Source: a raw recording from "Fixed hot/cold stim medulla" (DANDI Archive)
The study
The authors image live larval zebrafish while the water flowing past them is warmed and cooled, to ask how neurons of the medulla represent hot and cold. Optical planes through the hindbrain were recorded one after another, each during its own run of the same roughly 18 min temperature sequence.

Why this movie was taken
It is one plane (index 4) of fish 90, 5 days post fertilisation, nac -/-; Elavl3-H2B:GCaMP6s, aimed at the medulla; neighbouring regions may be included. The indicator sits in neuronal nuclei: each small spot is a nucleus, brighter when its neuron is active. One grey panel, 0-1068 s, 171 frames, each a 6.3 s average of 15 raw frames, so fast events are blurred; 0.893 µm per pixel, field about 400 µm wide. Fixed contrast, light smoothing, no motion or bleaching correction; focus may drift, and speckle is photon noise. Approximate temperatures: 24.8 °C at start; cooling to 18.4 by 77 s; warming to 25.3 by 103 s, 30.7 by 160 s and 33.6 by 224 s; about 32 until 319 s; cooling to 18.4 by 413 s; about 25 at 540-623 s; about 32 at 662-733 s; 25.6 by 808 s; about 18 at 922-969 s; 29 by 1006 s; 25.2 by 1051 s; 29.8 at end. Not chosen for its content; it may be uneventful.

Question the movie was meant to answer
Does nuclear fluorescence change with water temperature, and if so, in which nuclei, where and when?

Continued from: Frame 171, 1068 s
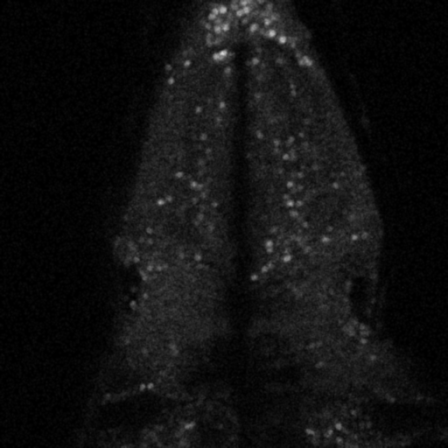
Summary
Elavl3-H2B:GCaMP6s reports calcium in neuronal nuclei of the hindbrain, a slow, indirect readout of firing. In larval zebrafish, trigeminal neurons are known to carry temperature there, where circuits turn it into behaviour.

In the heat, a nucleus beside the oblique string and its mirror-image partner brightened, and nuclei beside one lateral gap flared repeatedly (about 170, 220-239, 314, 666, 685, 710 and 748 s). Columns flanking the midline filled in at 163-195 and 641-704 s and partly at 1011-1037 s, but were brightest of all at about 415-420 s, near 18 °C. A compact medial cluster rose late in both long heatings and stayed bright well into cooling. The caudal band brightened in all three coolings and stayed bright through both long holds near 18 °C (413-497 and 922-969 s). A medial group and the midline-tip nucleus rose in each cooling but faded during those holds, before rewarming.

The tissue also moved with the temperature cycle, sliding about 6 µm along the body axis and changing depth, with a lag of roughly a minute. Matching views recur (82 and 924 s, 157 and 640 s, 276 and 741 s, 520 and 980 s). Nuclei smeared along the body axis mostly in the heat, suggesting that the fish moved.

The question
The movie answers this partly. Nuclear fluorescence changed repeatedly with temperature, but the same tissue returned at the same phase of each cycle, so repetition alone is not evidence of firing.

The best heat candidates changed while nearby landmarks stayed. The nucleus beside the string lit with warming at 94-101, 151-170, 641-660, 1018-1030 and 1062-1068 s, and was dark at 132 and 1043-1055 s while the string remained. A nucleus at the same place was also bright at 18 °C until about 515 s, perhaps another cell. The gap nuclei went dark at 182-207 s, when the water slipped to 28.6 °C, and relit above 32 °C. The columns are weaker candidates.

The caudal band is the best cold candidate, brightest through both cold holds and dimming within about 30 s of rewarming. Cold may brighten the indicator, though dim neuropil did not brighten in parallel. The band also brightened from 226 to 319 s in the heat, so depth contributes. No nucleus is proven to encode temperature or its rate of change.

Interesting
1. The tissue plane follows thermal history. Views recur with the cycle, in two other fish as well as another plane of this one, so slow expansion of the tissue or mount is a likely cause and would mimic reproducible responses. I am confident about the movement, less so about its cause. A calcium-independent nuclear marker and fast volumetric imaging would test it.

2. Heat-responsive cells may differ in kinetics. Gap nuclei flared in bursts of one to a few frames above about 30 °C, whereas the nucleus beside the string stayed bright through the long heat holds and followed short warmings within about 10 s. The former could be motor-related and the latter sensory. Confidence is moderate for the difference and low for the roles. Depth-corrected heat steps with tail recording would separate these.

3. The fish probably struggles more in the heat. Of the ten clearest candidate smeared frames, eight fell above 31 °C, which was only a fifth of the recording, and none below 20 °C. The strongest were at 214, 339 and 716 s; the one at 339 s came just after cooling began, still at about 29 °C. In two other fish and another plane of this one, smearing was likewise absent below 20 °C. Freely swimming larvae move faster at 34.5 °C and above than at 28.5 °C (PMC4294643). Smearing is indirect; tail tracking over many repeats would test it.

